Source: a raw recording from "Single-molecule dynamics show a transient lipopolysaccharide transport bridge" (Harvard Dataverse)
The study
The authors film single dye-labelled subunits (LptA, B, C, D or E) of the machine that carries LPS from the inner to the outer membrane of bacteria, inferred to be live Escherichia coli. Fast recordings serve for tracking, slower ones for spot lifetimes.

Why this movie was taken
It is one of many lifetime recordings, collected to measure how long spots last. Grey shows labelled LptC, the inner-membrane-anchored subunit; tag, dye and exact strain are not given. Cells are untreated, with no stimulus recorded during the movie. TIRF lights only the cell side next to the coverslip; cell outlines are not shown. These are the first 150 of 400 frames, 0.50 s apart, 0 to 74.8 s of 200 s; exposure is unknown. The view is a spot-rich 30.7 µm square cropped from an 82 µm field, enlarged 2x to 0.080 µm per pixel. It was lightly smoothed, with a static background subtracted and contrast fixed; the brightest objects saturate. There is no bleach or drift correction. Spots are diffraction-limited and can vanish by bleaching, blinking or leaving the lit zone; some may be dye on the glass.

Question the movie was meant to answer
How long do individual LptC spots remain visible, and do they stay in place or move during that time?

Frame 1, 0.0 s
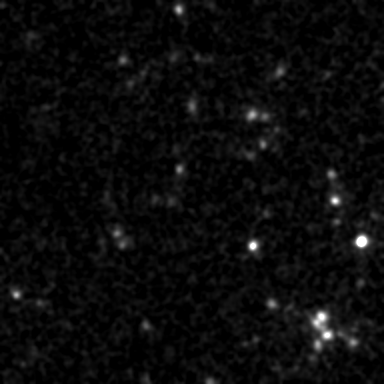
LptC molecules sit here at the coverslip-facing side of what are probably living E. coli, dotted through the inner membrane, where each is held by a single transmembrane helix with its periplasmic domain reaching outward. Structural and biochemical work on the Lpt machine shows that the ATPase LptB, with LptF and LptG, extracts LPS from the inner membrane. LPS then passes through LptC and a bridge of LptA to LptD/E, which inserts it into the outer surface. An LptC free of the bridge should diffuse in the membrane, whereas one locked into a complete bridge should be nearly still, tethered to a slow outer-membrane partner. Spot lifetime and mobility therefore probe how long such assemblies last, with bleaching setting an upper limit.

At this starting moment labelled LptC is sparse enough to resolve as separate spots, several grouped within a few micrometres, about the span of one or two cells. Most are compact, as expected for molecules that stay put during an exposure; fainter, smeared signals could be moving LptC or out-of-focus dye. Brightness varies widely, so the saturated spots probably hold several dyes or are dye stuck to glass. One frame cannot yet tell bound from mobile.

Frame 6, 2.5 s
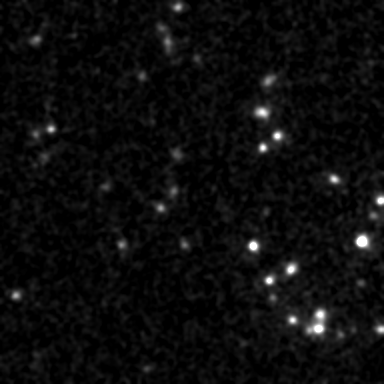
LptC now separates into a persistent minority and a population that rearranges within about a second. Two bright, isolated spots and a dimmer one on the opposite side hold position throughout. That fits tethering in a bridge, but dye stuck to glass would look the same. Inside the dense lower cluster, a bright focus appears by 1.0 s and keeps its place to 2.5 s while its neighbours reshuffle and thin out. This is a better candidate for LptC captured in an assembly, though overlapping molecules could contribute.

Elsewhere, a bright spot and its partner disappear between 0.5 and 1.0 s, and others emerge and last two or three frames, including a pair above the cluster. Diffusing LptC probably explains much of this: a single-helix membrane protein can move several tenths of a micrometre in 0.5 s and slip around the cell's curve out of the lit zone. Blinking and bleaching also contribute, so identities cannot be linked securely. Compactness in one frame, which I took as a sign of staying put, evidently does not predict persistence.

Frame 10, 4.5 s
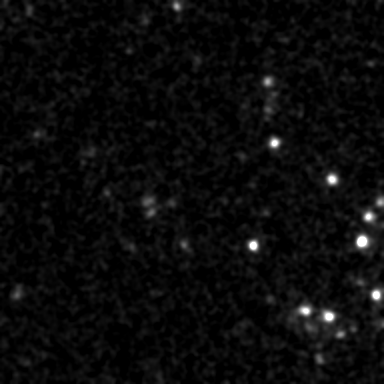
LptC keeps exchanging in the lower cluster while a few molecules hold still. The bright focus I proposed as captured there does not last: it smears at 3.0 s, and the cluster then reshuffles until two bright spots dominate by 4.5 s, so it was more likely a brief pause or overlap of mobile LptC. On the cluster's edge, a dimmer spot stays fixed for the full 2 s though its intensity flickers, making it a better candidate for tethered LptC.

In the chain of spots above the field's centre, a close pair gives way to one compact spot that keeps its position within about 0.1 µm from 3.5 to 4.5 s, possibly LptC slowed by a bridge. Above the cluster, another LptC stays put through 4.0 s and is gone at 4.5 s. Such an abrupt end suits bleaching or blinking of one dye, or release followed by fast diffusion; the frames cannot separate these. At 4.5 s a saturated compact spot appears beside the cluster, at a site that was dark at 4.0 s: captured LptC, dye leaving a dark state or dye landing on glass. The two brightest isolated spots remain unmoved, so adsorbed dye is still possible.

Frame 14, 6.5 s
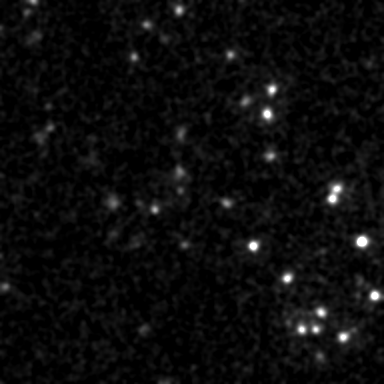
LptC switches between compact and smeared signals within territories about one cell wide, as expected if molecules alternately move and pause in the same inner membrane. The compact spot in the chain above centre, which I suggested was slowed by a bridge, is still sharp at 5.0 s after a shift of about 0.2 µm and gone by 5.5 s. Its hold therefore lasted about 1.5 s, and bleaching or release could have ended it. In a separate patch nearer the lower cluster, a spot bright at 4.5 s gives way to a dim smear at 5.0 s, and two close spots then resolve there from 6.0 to 6.5 s. Three bright spots stay fixed and sharp in the same frames, so defocus does not explain the smearing.

The lower cluster spreads and resharpens into separate spots, and one member shifts by roughly a third of a micrometre over 2 s. Just above it, a faint spot at 6.0 s becomes compact and bright without moving by 6.5 s, possibly LptC slowing or being captured. Beside the brightest fixed spot, another smears, dims and is gone by 6.5 s, which suits movement out of the lit zone at least as well as single-step bleaching.

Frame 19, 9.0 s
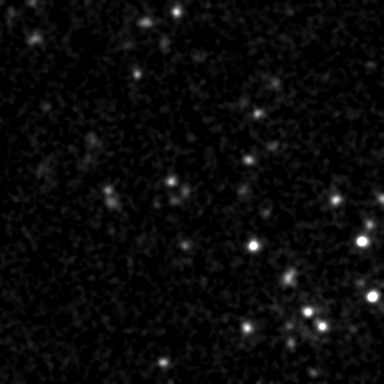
LptC shows holds of about 1 to 2 s that end in different ways. In the lower cluster, one molecule keeps its place from 6.5 to 8.0 s while its neighbours rearrange within half a micrometre, then is gone at 8.5 s, so it could have bleached or detached. Higher up, the upper member of a bright pair also holds to 8.0 s. It then shifts by roughly a third of a micrometre and dims, finishing as a smear, which fits LptC escaping a tether and resuming diffusion better than simple bleaching.

Beside the brightest fixed spot, a short streak at 7.0 s is followed by a dim spot that stays put from 7.5 s onward, possibly mobile LptC being captured. By contrast, the capture I proposed just above the cluster was brief or only a pause: that signal nearly vanishes at 7.5 s, then returns blurred. The two brightest isolated spots still do not move, and a faint one near the field's centre also holds throughout, at an intensity more consistent with a single tethered dye.

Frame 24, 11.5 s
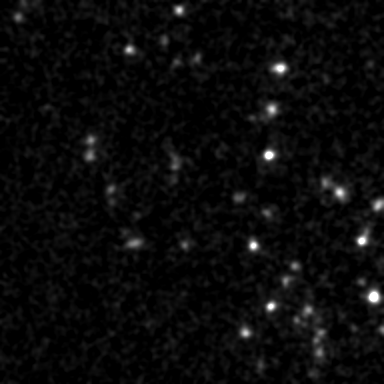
LptC gives its best candidate capture so far: a bright compact spot appears by 9.5 s in the chain of spots above the field's centre, where only a dim signal lay about 0.8 µm away at 9.0 s, and keeps its place through 11.5 s. Mobile LptC joining a bridge would look like this, but so would a dye emerging from a dark state or landing on glass. Its dimmer neighbour holds for about 1 s, fades and is gone by 10.5 s.

Just above the lower cluster, an elongated signal contracts to a compact spot at 9.5 s. It stays until 10.5 s, then dims nearly in place, so partial loss of overlapping dyes, blinking or movement during exposure fits better than clean release. On the cluster's edge, a faint smear also sharpens from 10.5 s and remains in place, as slowing LptC might. The cluster itself disperses, refocuses at 10.5–11.0 s and disperses again, so its members mostly remain mobile. The brightest fixed spots still do not move.

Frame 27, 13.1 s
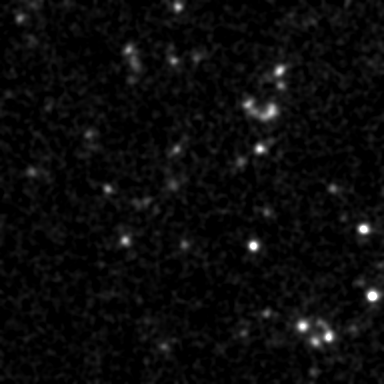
LptC leaves one of the field's steadiest sites here. The brightest spot, in place since the start, has dimmed and carries a streak at 11.5 s; by 12.0 s its site is empty. A bright compact spot now lies about 1.1 µm away, in the direction of the streak, and stays within 0.2 µm to 13.1 s. A weaker LptC was already near that place at 11.0 s. Either the bright one moved through the membrane to join it, or it was lost while its neighbour brightened. Movement would argue against dye stuck to glass.

In the chain above centre, the bright spot that I take to be my earlier capture candidate stays until 12.6 s, dimming and growing a tail. By 13.1 s its site is empty and a bright spot lies about 0.9 µm away. If they are the same molecule, it was released after roughly 3 s, and bleaching is not needed to explain the loss.

Just above it, a curved trace about 2 µm across at 13.1 s could be LptC moving during the exposure or several molecules overlapping. The lower cluster blurs, then resolves into separate spots that still shift, while the isolated bright spot below centre remains fixed.

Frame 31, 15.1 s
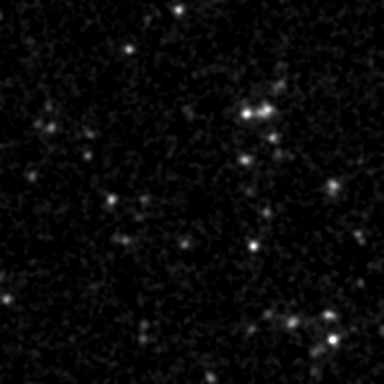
LptC shows two contrasting endings here. The bright spot beside the lower cluster, present since 4.5 s, stays sharp at 14.6 s and is gone from its site at 15.1 s, after a hold of about 10 s. Loss within one frame interval suits bleaching or blinking, though the spot is saturated, so the number of dyes stays unknown. It had crept about 0.4 µm during its stay, which fits LptC on a slow tether better than dye stuck to glass. Fast detachment and escape remains possible.

The LptC about 1.1 µm from the emptied brightest site shifts by about a third of a micrometre at 14.6 s and becomes a dim, split signal at 15.1 s. That resembles release into diffusion after 2 to 2.5 s.

In the upper chain, the curved trace at 13.1 s contracts, then separate spots line a similar arc at 14.6 s, favouring several molecules in one membrane. Just below, LptC holds from 13.6 to 15.1 s, while the lower cluster keeps reshuffling. The isolated bright spot below centre persists.

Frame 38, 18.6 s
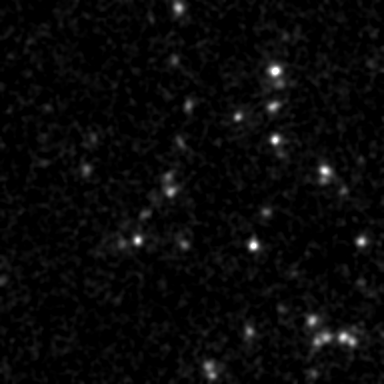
LptC returns here to a site it had left. The position of the brightest spot, empty since 12.0 s, is occupied again from 16.6 s through 18.6 s, within about 0.1 µm of the old place but dimmer. A fixed partner recapturing LptC would do this, as would a dye recovering from a dark state; the earlier spot's possible move favours recapture slightly.

In the upper chain, the molecule just below the former bright pair holds until 17.6 s, extending its dwell to about 4 s. It then elongates and settles roughly 0.2 µm away, perhaps loosening a tether or being joined by another molecule. Above it, a bright compact spot is present by 17.1 s, shifts slightly, then stays put to 18.6 s, as newly bridged LptC might. The left half of the pair splits apart and is gone by 17.1 s. The right half brightens to saturation, then dims and drifts from 18.1 s, so meeting and separation of mobile LptC fits better than bleaching alone.

To one side of a faint, steady spot near the centre, another LptC keeps its site from 15.6 s, dims at 17.6 s and recovers in place. Such flicker would cut apparent lifetimes short without release. The lower cluster stays mobile, and the isolated bright spot below centre stays fixed.

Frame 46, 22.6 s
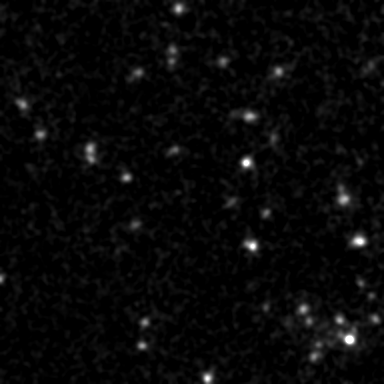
LptC again splits into sites that stay occupied and molecules that roam. A faint spot near the centre stays put through 22.6 s, as does the isolated bright one just below it, which has held its place since the start, about 22.6 s. From 21.1 s a dimmer shoulder sits about half a micrometre to its side, so a second molecule has probably come alongside. Another faint spot near the centre, steady since 0.5 s, ends here: it is dim at 19.6 s and gone by 20.1 s without drift, as bleaching of one dye would look, after about 19 s.

The refilled brightest site surges at 19.1 and 22.1 s without losing its place, so its intensity reflects more than one steadily emitting dye; passing LptC overlapping a held one would do this.

In the upper chain, the top spot, likely my latest capture candidate, dims at 19.1 s and is off its site at 20.1 s. Signal is back there at 20.6 and 22.1 s, so blinking or revisits fit better than one stable bridge. Lower in the chain, a dim spot at 22.1 s brightens in place, a new capture candidate.

Beside the lower cluster, LptC appears alternately at two places 1.6 µm apart, consistent with diffusion within one cell.

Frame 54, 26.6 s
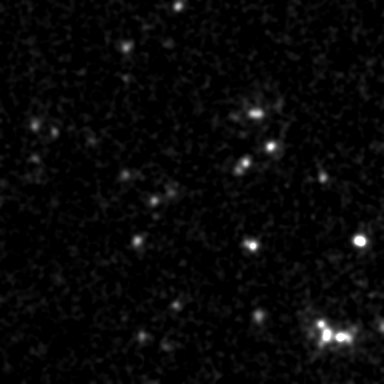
The faint site near the centre ends its stay here: still sharp and in place at 25.1 s, it is gone at 26.1 s with no visible drift. It had been occupied since the start, about 26 s, far longer than the roaming population. It brightened slowly for 20 s and then nearly doubled from 23.1 s, so it was not one steadily emitting dye. No roaming LptC has been seen within about 1.6 µm of it, so dye on glass is at least as likely as a bridge. Just below, the isolated bright spot and its shoulder stay half a micrometre apart, extending that hold to 26.6 s in equally empty surroundings.

In the upper chain, LptC at the top dims in place by 26.1 s and vanishes by 26.6 s. The candidate lower down keeps its site for about 4 s and gains a neighbour.

By contrast, two bright spots appear together at 24.6 s above the refilled brightest site; by 26.1 s one is gone and the other dim. The cluster's LptC repeatedly re-sorts along a 2 µm line, probably one cell's membrane.

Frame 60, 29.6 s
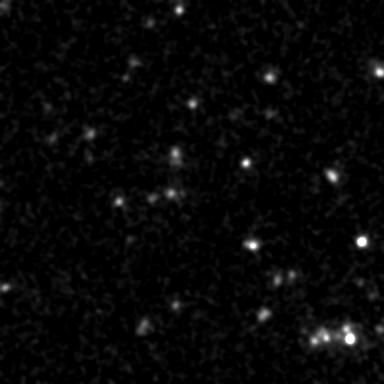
LptC in the lower cluster is less uniformly mobile than I described. At its outer end, two molecules about 0.7 µm apart keep their places through 29.1 s while neighbours re-sort. The inner one is gone at 29.6 s with no visible drift, suiting bleaching, blinking or fast release; the outer one stays. Two nearby bridges in one cell would explain such a pair.

The long-held spot below centre stays put, reaching 29.6 s. Its shoulder disappears from 27.1 to 27.6 s and returns in place, so a blinking held molecule is likelier than two separate visits. In the upper chain, the candidate from 22.1 s reaches about 7.5 s, but its neighbour is lost.

Roaming LptC contrasts between these sites: a spot appearing at 28.1 s resolves by 29.1 s into two about 1 µm apart that dim together. Beside the cluster, another signal saturates from 27.1 s, splits at 28.1 s and then shifts by over 1 µm between frames, as a chance overlap of diffusing molecules would.

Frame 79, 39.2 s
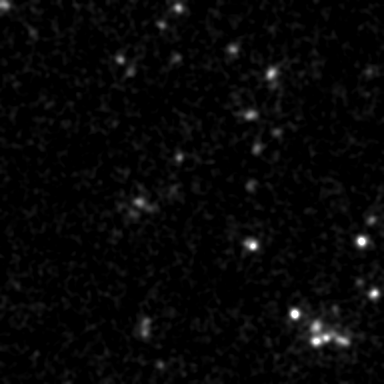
LptC in the lower cluster now shows holds much longer than its reshuffling suggested. A site in the middle is occupied in nearly every frame from 29.6 to 39.2 s, while neighbours brighten, split and move within a micrometre. About 2 µm away, another LptC holds its place from 32.6 to 37.7 s, then gives way to an elongated smear. That looks more like release into diffusion than bleaching. So bridged and roaming LptC probably share this patch of membrane, and calling the cluster mostly mobile undersold its tethered members, though repeated visits to one site could look the same.

Near the field's centre, a dim LptC settles by 31.1 s and, from 32.6 s, keeps its place to 39.2 s within about 0.1 µm while neighbours roam nearby, a good candidate for bridged LptC. Below centre, the isolated spot and its shoulder still stay put, extending that hold to 39.2 s. In the upper chain, a dim LptC stays until 38.7 s and is gone by 39.2 s, so bleaching or release could have ended it. Near the cluster, another creeps about 0.4 µm over 6 s, dims and is lost, as loosely held LptC might. The brightest site, refilled at 16.6 s, has stayed occupied and fixed for about 22.5 s.

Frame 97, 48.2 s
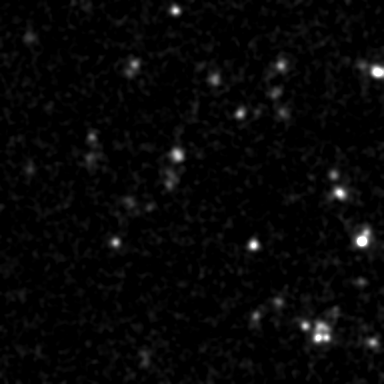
LptC in the lower cluster now gives clearer evidence that tethered and roaming molecules share one patch of membrane. The cluster is crowded at 40.7 s and nearly empty at 45.2 s, yet its middle site is occupied in that sparse frame and in most others. Overlapping LptC hides it for about 2 s from 40.2 s, so its 18.5 s of occupancy could include repeat visits. Beside it, a bright LptC creeps about 0.4 µm from 40.7 to 43.7 s; later spots there lie up to 2 µm apart, so it was probably never firmly bridged.

Below centre, the isolated spot reaches 48.2 s, but its shoulder is absent in every check from 43.7 s. My blinking explanation no longer covers this longer loss, so bleaching or release is likelier. Near the brightest site, another LptC stays put to 42.2 s, shifts about a third of a micrometre by 43.7 s and is gone by 44.7 s, as release followed by diffusion would look. The brightest site itself stays occupied and fixed, as does the dim LptC near the field's centre.

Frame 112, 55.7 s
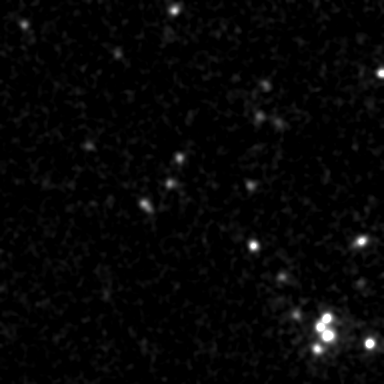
The isolated spot below centre remains the longest hold, sharp and unmoved to 55.7 s since the start. If one dye stayed throughout, it puts a lower bound on how long that dye can survive. No roaming LptC has come within about 1.6 µm of it, however, so it may sit on the glass rather than in a bridge.

The brightest site, by contrast, broadens from 52.2 s and by 55.7 s is much dimmer and elongated at the same place. Loss of one emitter while another remains would explain this, so the site probably holds several dyes; LptC moves about beside it, which favours a cell over bare glass.

Holds inside trafficked patches look more like bridges. Near centre, the dim LptC has kept its place since about 32 s while others roam nearby. Beside the lower cluster, a bright one appears by 50.2 s and has not moved since.

Within the cluster, LptC thins to one prominent spot at 52.2 s, the middle site, then several bright spots crowd back by 55.7 s. Such rapid return suits roaming molecules moving in and out of the lit zone around tethered ones.

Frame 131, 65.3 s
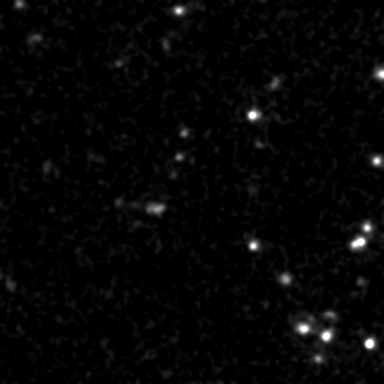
LptC finally leaves the brightest site: after holding since 16.6 s, about 41 s, it is dim at 57.2 s and gone at 57.7 s, following stepwise dimming that suits loss of several dyes in turn. The site then stays empty at 58.7 s; dim signal appears about 0.4 µm to its side near 60.2 s, fades, and a bright, elongated spot is back by 65.3 s. Revisits or blinking fit better than one continuous bridge. About 1.2 µm away, a new LptC holds from 58.7 s onward.

The isolated spot below centre is sharp and unmoved to 65.3 s. The bright one beside the lower cluster reaches about 15 s. Near centre, the dim LptC keeps its site despite changing brightness and neighbours, a hold of about 33 s.

The lower cluster's bright stack thins and spreads by 58.7 s. A spot at the middle site is still found in most frames, while another at the cluster's flank shuttles about 1 µm. This supports tethered and roaming LptC sharing one membrane. Near the field's upper edge, an isolated spot creeps about 0.3 µm while other sites stay fixed, so stage drift is unlikely; a loose tether or slight movement of whatever carries it could explain it.

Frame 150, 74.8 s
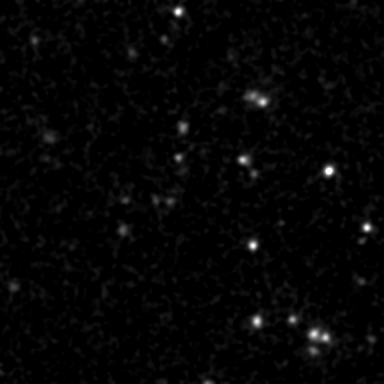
LptC ends this stretch still split between lasting and roaming molecules. Below centre, the isolated spot has been sharp and unmoved for the full 74.8 s, but in surroundings no roaming LptC enters. Among trafficked patches, the dimmer hold near centre reaches about 42 s, and the LptC beside the old brightest site about 16 s. In the lower cluster the middle site stays occupied in nearly every frame while its neighbour shifts by about 1 µm. Its repeated surges suggest passing LptC overlapping a tethered molecule.

Other sites empty abruptly: the bright LptC at the cluster's flank is gone by 66.8 s, after about 16 s, which bleaching or release could explain. Between the cluster and the spot below centre, LptC is absent at 66.8 and 71.8 s but back near the same place afterward. Blinking or revisits fit, so single gaps cannot be counted as unbinding.

Near centre, several LptC line an arc of about 3.5 µm at 71.8 s, then blur and scatter, probably sharing one cell's membrane. Holds among roaming LptC therefore range from seconds to about 40 s, with bridge lifetime still inseparable from dye survival.

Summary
In the known Lpt machine, LptB, LptF and LptG extract LPS from the inner membrane and pass it through LptC and an LptA bridge to LptD/E. LptC should diffuse when free and become nearly still in a complete bridge; another inner-membrane protein, TolA, slows to outer-membrane-protein mobility once linked across the envelope [PMC5852019].

From 0 to 74.8 s, roaming LptC rearranged within 0.5 to 1 s, and its accumulated positions trace rod outlines about 3–4 µm long. Capture-like stops often lasted 1 to 4 s, and some ended with movement (about 8.5–9, 14.6 and 37.7 s). Others vanished in place (20, 26 s). Inside trafficked rods, a few sites held far longer: the brightest site at 0–11.5 and 16.6–57.2 s, one near centre from about 32 s to the end, and the cluster's middle site through most frames from 25.6 s. Tethered and roaming LptC thus probably shared one membrane.

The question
Partly. Roughly four-fifths of signals stay within 0.2 µm for no more than two frames; they usually shift, smear or reappear nearby. A minority holds for 5 to 42 s within about 0.1–0.2 µm. Only the site below centre is filled in all 150 frames (spread about 0.02 µm), but no roaming LptC comes within 1.6 µm of it, nor of two faint central spots that lasted 19 and 26 s, so these may be dye on glass and should not be pooled with bridges. Holds ending in movement suggest release; abrupt losses could be bleaching, blinking or release. Visible duration is thus not bridge lifetime, and holds still running at 74.8 s are cut off. Crowding also makes identities insecure, so I cannot give a reliable average.

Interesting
1. An isolated spot near the upper edge is bright in every frame yet wanders within about 0.4 µm, while the site below centre barely moves, so drift is excluded. Almost no roaming LptC passes nearby, so loosely attached material is as likely as a bridge to a confined outer-membrane partner. Sure of the motion, unsure of the cause. Test: two-colour tracking with LptD, plus cell outlines.

2. LptC left the brightest site at 12.0 s and was back within about 0.1 µm at 16.6 s, then held for 41 s; as it left, a bright spot stood 1.1 µm away in the same rod. A fixed LptD/E or LptB2FG complex might capture LptC repeatedly. Moderate confidence, because a dark dye could also reappear. Test: co-image LptD or LptF, and see whether LptA depletion abolishes the returns.

3. Visible LptC thins by roughly a quarter between 0 and 74.8 s (about 33 to 24 spots per frame), yet a replicate LptC recording shows no lasting fall. Bleaching is therefore probably slow, or unlit LptC replenishes the lit membrane. Moderate confidence, from threshold counts. Test: count all 400 frames at several laser powers and intervals, with fixed-cell and unlabelled-strain controls.

